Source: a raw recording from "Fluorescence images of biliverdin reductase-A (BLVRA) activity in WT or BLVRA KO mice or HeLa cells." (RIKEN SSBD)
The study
SV40 large T-immortalised mouse embryonic fibroblasts from wild-type or Blvra-/- mice express NIR-GECO1-P2A-EGFP. NIR-GECO1 needs biliverdin as chromophore; biliverdin reductase-A converts biliverdin to bilirubin. Cells were imaged before and after ionomycin in two independent experiments.

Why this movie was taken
It is a wild-type control given 1 uM ionomycin, a calcium ionophore, for comparison with knockout cells. Left, grey: NIR-GECO1 (635 nm excitation), an inverse indicator that dims when calcium rises; weak signal may include autofluorescence. Right, green: free EGFP (488 nm), an expression reference, not a calcium sensor. Same field, one confocal plane, 20x, 1.242 um/pixel, about 611 x 621 um per panel. 23 unevenly spaced frames, 0 to 605 s. Addition time is not recorded; it is inferred between frames 3 and 4 (43-67 s), where the field jumped 28 um and focus may have shifted. The jump was removed by translation and cropping. Light smoothing; fixed contrast per channel, gamma 0.7, so brightness cannot be compared between panels or movies. No bleach correction; the brightest EGFP saturates.

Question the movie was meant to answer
Does NIR-GECO1 signal in wild-type fibroblasts change around and after ionomycin addition, and how does it compare with the EGFP reference?

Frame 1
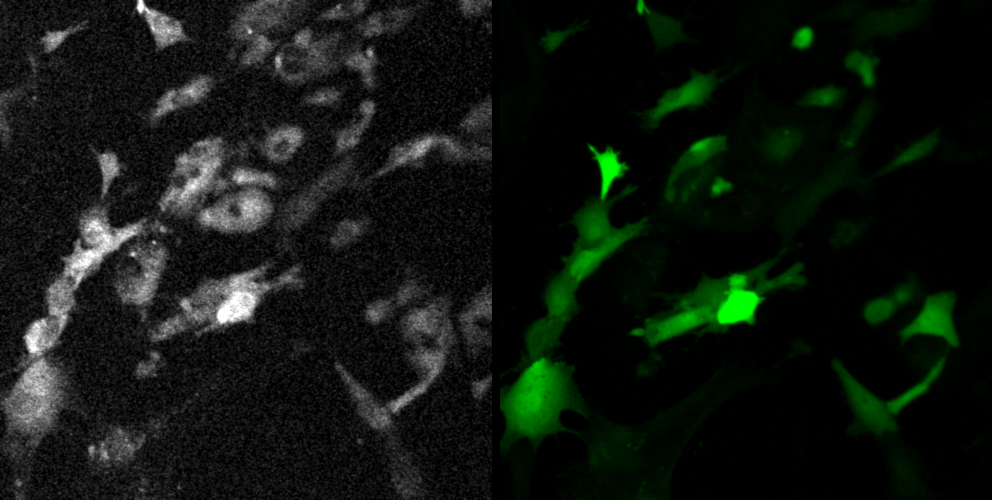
These wild-type mouse embryonic fibroblasts are at rest before ionomycin, and their near-infrared calcium sensor depends on a pigment that they also destroy. Heme oxygenase opens heme into biliverdin, and BLVRA reduces biliverdin to bilirubin. NIR-GECO1 must capture biliverdin to fluoresce, so active BLVRA should leave much of the sensor as dark apoprotein. EGFP matures its own chromophore and, made from the same transcript through P2A, reports how strongly each cell expresses the construct.

Resting fibroblasts hold cytosolic calcium near 100 nM using plasma-membrane and ER pumps. Ionomycin will carry calcium across membranes and release ER stores, and calcium-bound NIR-GECO1 should dim, but only where enough holo-sensor exists.

The spread, spindle-shaped and branched cells vary widely in EGFP, as expected of uneven expression, and NIR signal follows it only loosely. One compact cell in the central cluster is bright in both channels, probably carrying real sensor, while a small spiky cell with intense EGFP gives only modest NIR signal. Conversely, an oval cell with almost no EGFP has clear NIR signal around a darker centre, so autofluorescence probably contributes there. One frame cannot separate little chromophore from high calcium; the response to ionomycin will test this.

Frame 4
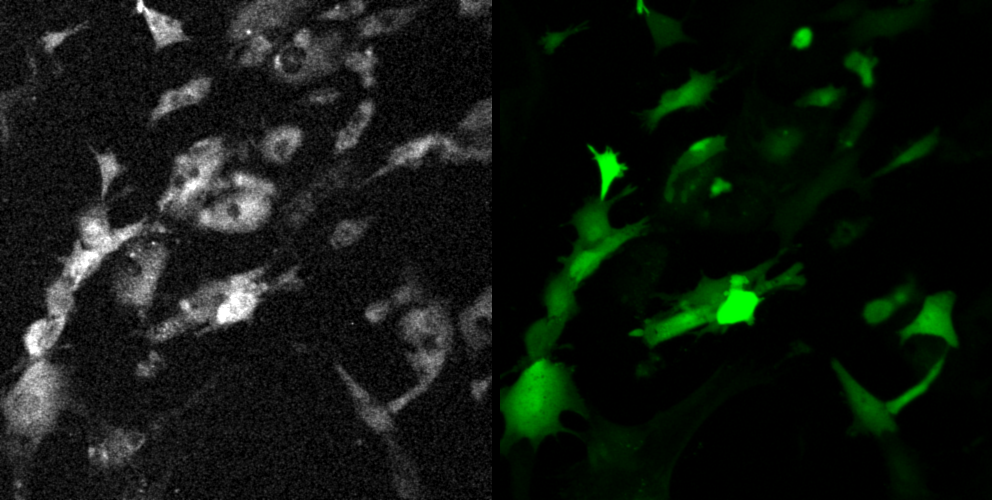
Ionomycin has probably only just reached these fibroblasts, at most 24 s before this frame (67 s by the recorded times), and most show no calcium response yet in NIR-GECO1. In other cells the ionophore usually raises cytosolic calcium within seconds to tens of seconds, so a sensor holding biliverdin should soon dim. The compact, highly expressing cell, the spiky cell and the large cell at the chain's end keep their resting NIR signal. EGFP steps up by 10-20% in many thinner cells, and NIR rises similarly in EGFP-poor oval cells, so the focal plane probably shifted; a small early sensor loss could hide beneath that gain.

The clearest loss is in two thin structures: the broad, faint fibroblast beyond the oval cells and the curved process below the triangular cell. Both lose nearly 40% of their NIR signal while their EGFP brightens, which a shift out of focus would not readily explain. Calcium has therefore probably risen there first, perhaps because a thin cell body or process has much membrane for its volume.

The oval cells stay bright without EGFP, supporting a calcium-insensitive, probably autofluorescent contribution. Whether BLVRA limits the holo-sensor cannot be judged yet.

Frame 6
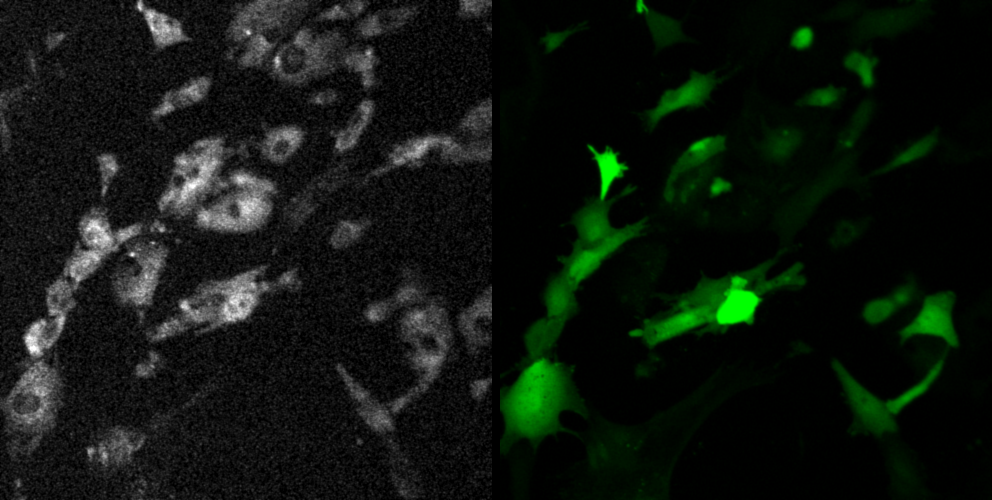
Cytosolic calcium has now probably risen in many expressing fibroblasts, because NIR-GECO1 dims selectively in cells with clear EGFP. Between 67 and 114 s the compact, spiky and large cells and the middle of the chain lose about 35-45% of their NIR signal, and one small spindle cell apart from the clusters loses two-thirds; little more is lost by 135 s. The chain's top cell has so far fallen much less, so the cells do not respond in step. EGFP holds steady wherever it is unsaturated, and the oval cells with almost no EGFP stay bright, which argues against a general focus or illumination loss; the abrupt fall argues against simple bleaching.

Nuclei in the compact and large cells now appear as darker regions inside brighter cytoplasm. In the large cell the nucleus loses about 60% of its signal and the surrounding cytoplasm about 30%. Free sensor probably filled both compartments, and calcium entering the nucleus through its pores would dim it there too, leaving mainly cytoplasmic autofluorescence, perhaps with some undimmed sensor.

These wild-type cells therefore hold appreciable working holo-sensor despite BLVRA. How much of the remaining NIR signal reports calcium differs between cells: little is left in the small spindle, much more in the others.

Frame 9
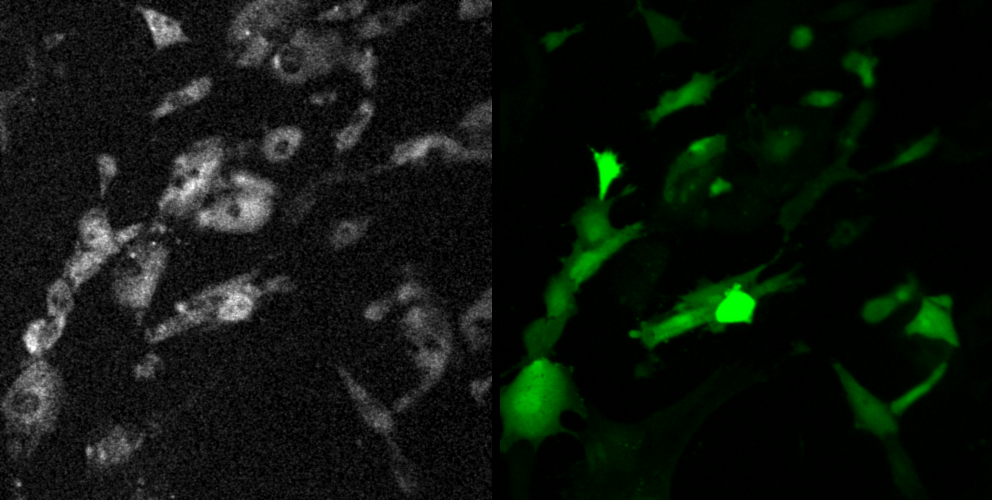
Calcium probably stays high in most responding cells, while others are still loading and the fibroblasts begin to retract. NIR-GECO1 shows no recovery, as expected if the ionophore keeps moving calcium faster than the pumps remove it. The triangular cell dims more slowly, to about 55% of its 67 s level by 220 s, and the long spindle below it starts to follow. EGFP falls far less in both, so late calcium entry is likelier than bleaching, although an NIR-bright neighbour overlaps the triangular cell.

EGFP outlines draw in from about 188 s. The broad, faint fibroblast narrows into a branched strand, a flat fibroblast beside the oval cells pulls back its thin margin and leaves beads behind, and the spiky cell loses short projections. A cleft separates the upper corner of the triangular cell from its body. The EGFP-poor oval cells keep their shape and NIR signal, so focus drift alone is an unlikely cause.

In mouse fibroblasts with raised calcium, myosin light-chain kinase and Rho signalling increase myosin activity [PMC10550287], and calpain can cut adhesion proteins. Either could drive this retraction, though neither is measured here.

A small rounded cell far from the others loses more than half its EGFP between 135 and 220 s without shrinking, perhaps the first to leak soluble protein.

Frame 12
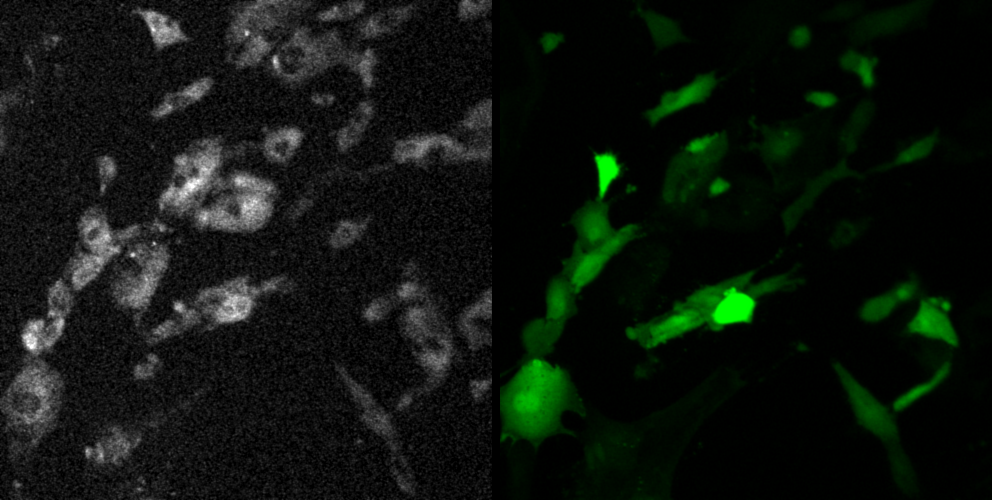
Calcium now reaches its full effect in some late-responding fibroblasts while others sit near their low plateau. The chain's top cell, little changed until about 190 s, loses its NIR-GECO1 signal now: its nucleus falls by nearly two-thirds between 188 and 311 s, with steady EGFP, so it turns from bright to darker than the cytoplasm. Bleaching or thinning would not single out one cell or spare its EGFP, so calcium probably rose late there. The long spindle completes its own fall by 257 s.

Retraction continues. The spiky cell smooths into a taper, and a side process of the chain's top cell breaks away, leaving a small beaded remnant. The very broad, pale fibroblast below the chain withdraws its long process and leaves dotted fibres on the substrate, as happens when a tail pulls free from lasting adhesions. The strand cell thins further.

The corner cut off from the triangular cell rounds into beads by 257-311 s, and the compact cell's knob is the shrunken remainder of a protrusion present at rest. Both look more like retracting or severed edges than fresh blebs pushed outward by pressure. In lymphoma cells ionomycin disrupts actin and releases membrane particles [PMC3918691], which could contribute.

The EGFP-poor oval cells hold their NIR signal, still consistent with autofluorescence.

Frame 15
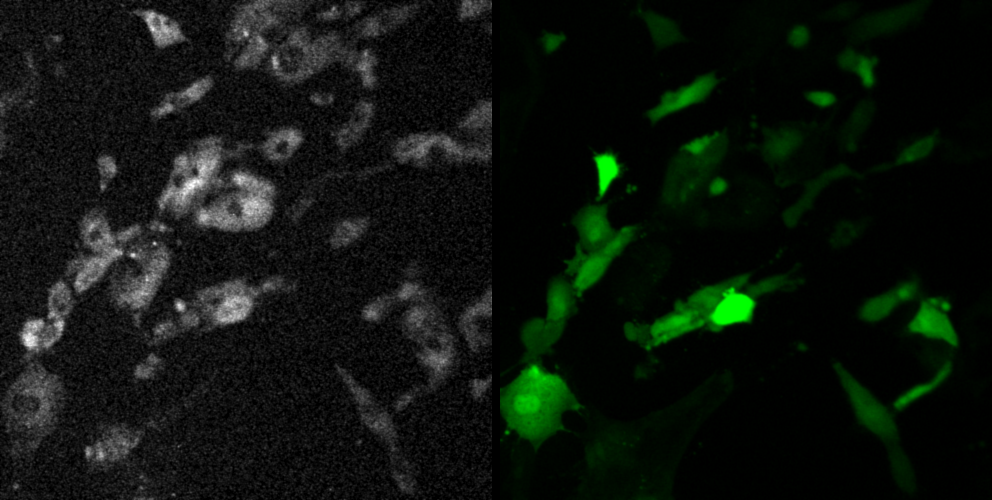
Calcium-loaded fibroblasts lose still more NIR-GECO1 signal in two cells while their structure reorganises. The large cell at the chain's end drops a second time, abruptly: its cytoplasm loses about 30% between 362 and 390 s and its nucleus about 20%, with steady EGFP. The cytoplasm of the chain's top cell falls by about a third from 311 to 390 s after its nucleus had dimmed. A further calcium rise, perhaps as buffering or pumping fails, would fit; loss of the sensor itself cannot be excluded. Other cells stay near their low level without recovery.

In the large cell, EGFP becomes more prominent in the nucleus, about 1.8 times the surrounding cytoplasm against 1.5 at rest, while the margin turns ragged and spiky, probably as retraction leaves adhesion-anchored fibres. Cytoplasmic EGFP does not fall, so leakage is unlikely; thickening around the nucleus as the cell contracts is a better explanation. The same nucleus stays dark in NIR, so the surrounding NIR ring does not follow free protein. This strengthens the case for cytoplasmic autofluorescence, although NIR-GECO1 is larger than EGFP and may enter nuclei less freely.

The elongated cell beside the compact one breaks into lobes along its tail, as would follow cortical contraction or cytoskeletal breakdown. Beads persist beside the triangular cell and knobs on the compact one.

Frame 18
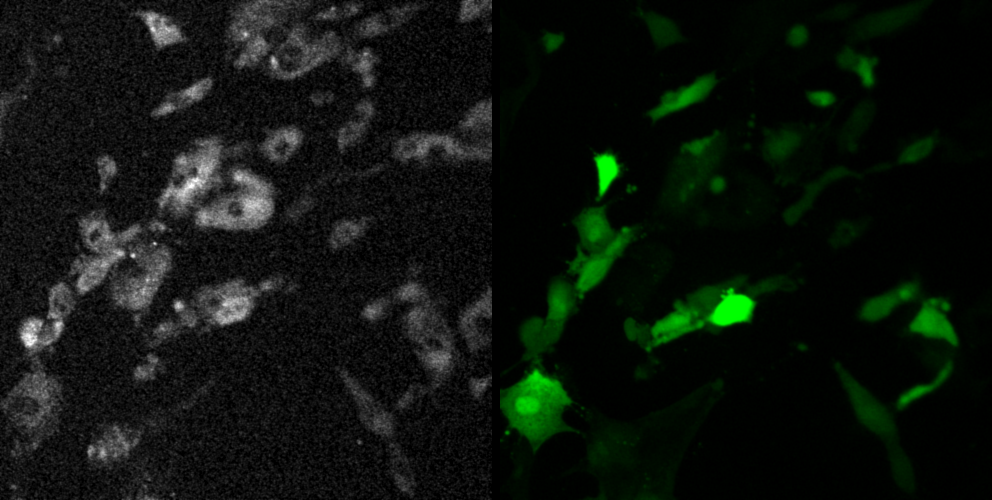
Calcium-loaded fibroblasts keep pulling in, and several now begin to lose free EGFP, while NIR-GECO1 stays on its plateau. The large cell at the chain's end changes most in outline: its rounded margin draws into concave arcs between fixed corners, leaving thin fibres and beads outside. This is what contraction against surviving adhesions would produce. EGFP remains strong in its cytoplasm, especially toward the apex facing the chain, where the cell is probably thickening, and its NIR signal holds level after the earlier drop.

The paler cell behind the compact one loses about half of its EGFP brightness between 390 and 470 s while its outline hardly changes, and its extension narrows and fades. The long spindle loses about a third with little change in NIR, and the EGFP-bearing cells lying against the ovals fade too. The chain and large cells keep theirs, so bleaching alone is a poor explanation; leakage of soluble protein through damaged membranes is likely, though not measured.

On the compact cell, the remaining knob divides into a small cluster, a sign of continued membrane remodelling rather than a clear new bleb. The broad pale fibroblast below the chain keeps withdrawing its process. The EGFP-poor oval cells stay bright in NIR, still pointing to autofluorescence.

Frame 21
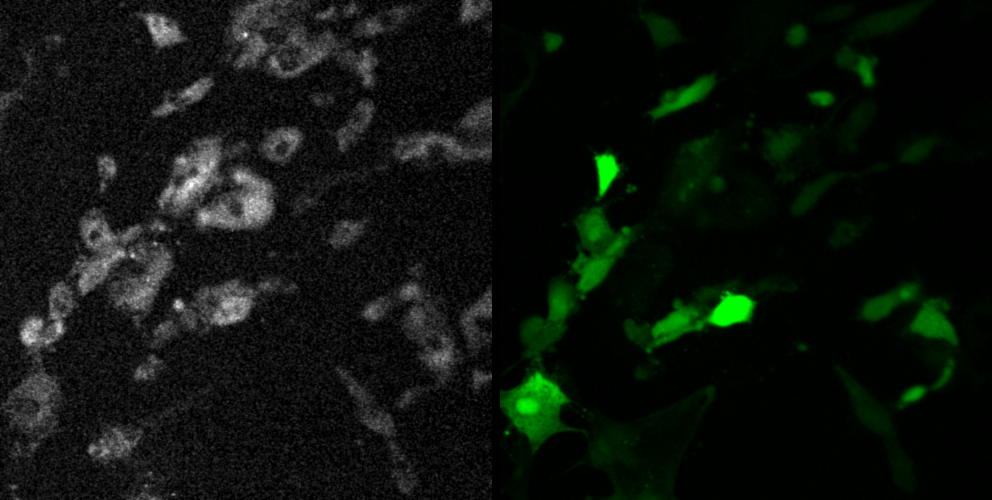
Calcium-loaded fibroblasts are now breaking up their thin processes, and more of them are losing soluble protein. EGFP in the curved process below the triangular cell starts as an almost continuous band, then gathers by about 525 s into an oval swelling joined to a second piece by a narrow neck. Such pearling occurs in other cells when membrane tension acts on a process whose cytoskeleton has failed; calpain or calcium-driven microtubule disassembly could contribute. The strand cell meanwhile shortens into a thicker spindle, consistent with recoil after its far end releases.

EGFP loss spreads and deepens. The long spindle falls to about a quarter of its resting brightness by 554 s and the paler cell behind the compact one to under a third, while the triangular cell and the strand's upper neighbour also fade. The strand itself keeps most of its EGFP as it condenses. The spindle's NIR signal hardly changes over the same interval, as expected if free EGFP leaks while organelle autofluorescence stays. Chain and large cells hold their EGFP, so bleaching or a general focus change is a poor explanation; leakage is likely, but the saturated compact cell cannot be judged.

NIR-GECO1 shows no recovery, and the EGFP-poor oval cells remain bright.

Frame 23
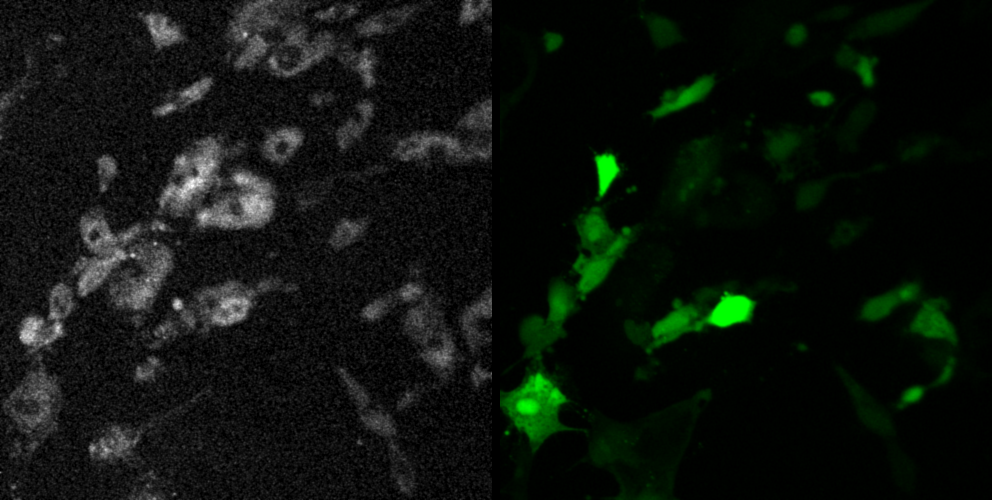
Some calcium-loaded fibroblasts continue to lose free EGFP, probably through leaky membranes, while NIR-GECO1 stays low to the end. EGFP fades further in the long spindle, in the strand's small neighbour and in the triangular cell, which also turns patchy; the strand cell loses a little. The chain and large cells hold theirs, so uniform bleaching is a poor explanation. The long spindle remains visible in NIR, as expected if soluble protein escapes and organelle autofluorescence stays, though thinning or focus could still contribute. The curved process thins between its beads, so pearling continues.

The compact cell's nucleus darkens further within its NIR ring by 581-605 s, without a comparable fall in its cytoplasm; slight focus change or residual sensor loss could do this.

Overall, these wild-type cells gave a selective, sustained NIR fall over largely steady EGFP, beginning within about a minute of the presumed addition in most but minutes later in a few, then changed shape and in part lost EGFP. That shows working holo-sensor in wild-type cells. The size of the fall does not by itself show that BLVRA limits the sensor; that needs the knockout comparison.

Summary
NIR-GECO1 fluoresces only with bound biliverdin, which BLVRA reduces to bilirubin, and it dims as calcium rises. EGFP, from the same transcript, marks expression without sensing calcium. At rest (0-43 s), NIR signal followed EGFP only loosely across these wild-type fibroblasts. After the inferred ionomycin addition (43-67 s), two thin structures dimmed by 67 s and most expressing cells lost about 35-45% of their NIR signal between 67 and 114 s, while EGFP held steady where unsaturated. Responses were staggered: the triangular cell dimmed by 220 s, the long spindle by 257 s, the chain's top cell mainly at 220-362 s, and the large cell dropped again at 362-390 s. Nothing recovered by 605 s, as expected if ionophore entry outpaces calcium pumps.

Cell shape changed more slowly. Margins and processes retracted from about 188 s, severed edges rounded into beads by 257-311 s, and the large cell's margin drew into concave arcs by 470 s. A process beaded by about 525 s. Cells lost EGFP one by one, first a rounded cell before 220 s, then several from about 416 s. Myosin contraction, calpain and membrane damage are plausible causes, none measured here. EGFP-poor oval cells stayed bright in NIR throughout, probably from autofluorescence.

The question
The movie answers largely. NIR signal falls clearly and selectively in expressing fibroblasts: compare 43 s with 135 s in the compact, spiky, mid-chain and large cells, where EGFP changes little. EGFP-poor oval cells hardly fall, which argues against general focus or lamp loss. A calcium rise with working holo-sensor is the likeliest reading. However, the addition time is inferred, focus probably shifted then, and bleaching is uncorrected. Where EGFP later falls it becomes a poor reference. In one other wild-type field and three knockout fields of the same dataset, expressing cells also dimmed, and the fractional falls overlap between genotypes (to roughly 50-70% of rest early on). NIR followed EGFP more closely at rest in the knockout fields (rank correlation 0.59-0.75, against 0.22 and 0.46 in the wild-type ones). That would fit more holo-sensor over autofluorescence without BLVRA, but the fields are few and their brightness cannot be compared.

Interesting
1. Expressing cells kept a cytoplasmic NIR ring after their nuclei darkened, whereas one small spindle cell lost about 80% of its NIR signal. The residual may be organelle autofluorescence that varies between cells; I am fairly confident. Image construct-free cells under the same settings, and test whether added biliverdin raises nuclear as well as cytoplasmic signal.

2. The chain's top cell lost its nuclear NIR signal minutes after its neighbours, with steady EGFP. Calcium probably rose late there, with moderate confidence; uneven ionophore loading or stronger calcium extrusion could explain it. Add a second calcium indicator and deliver ionomycin by rapid perfusion.

3. EGFP fell unevenly: the rounded cell, paler cell, long spindle and triangular cell faded while the chain and large cells held. Selective membrane leakage is likely but not proven; thinning, focus or acid quenching of EGFP could contribute. Add a membrane-impermeant DNA dye, take z-stacks, and include vehicle and pH controls.

4. In most cells retraction and beading followed the sensor fall by a minute or more, suggesting that sustained calcium engages slower cytoskeletal machinery. The mechanism is uncertain. Compare vehicle, calcium-free medium, myosin II inhibition and calpain inhibition while imaging actin, microtubules and adhesions.

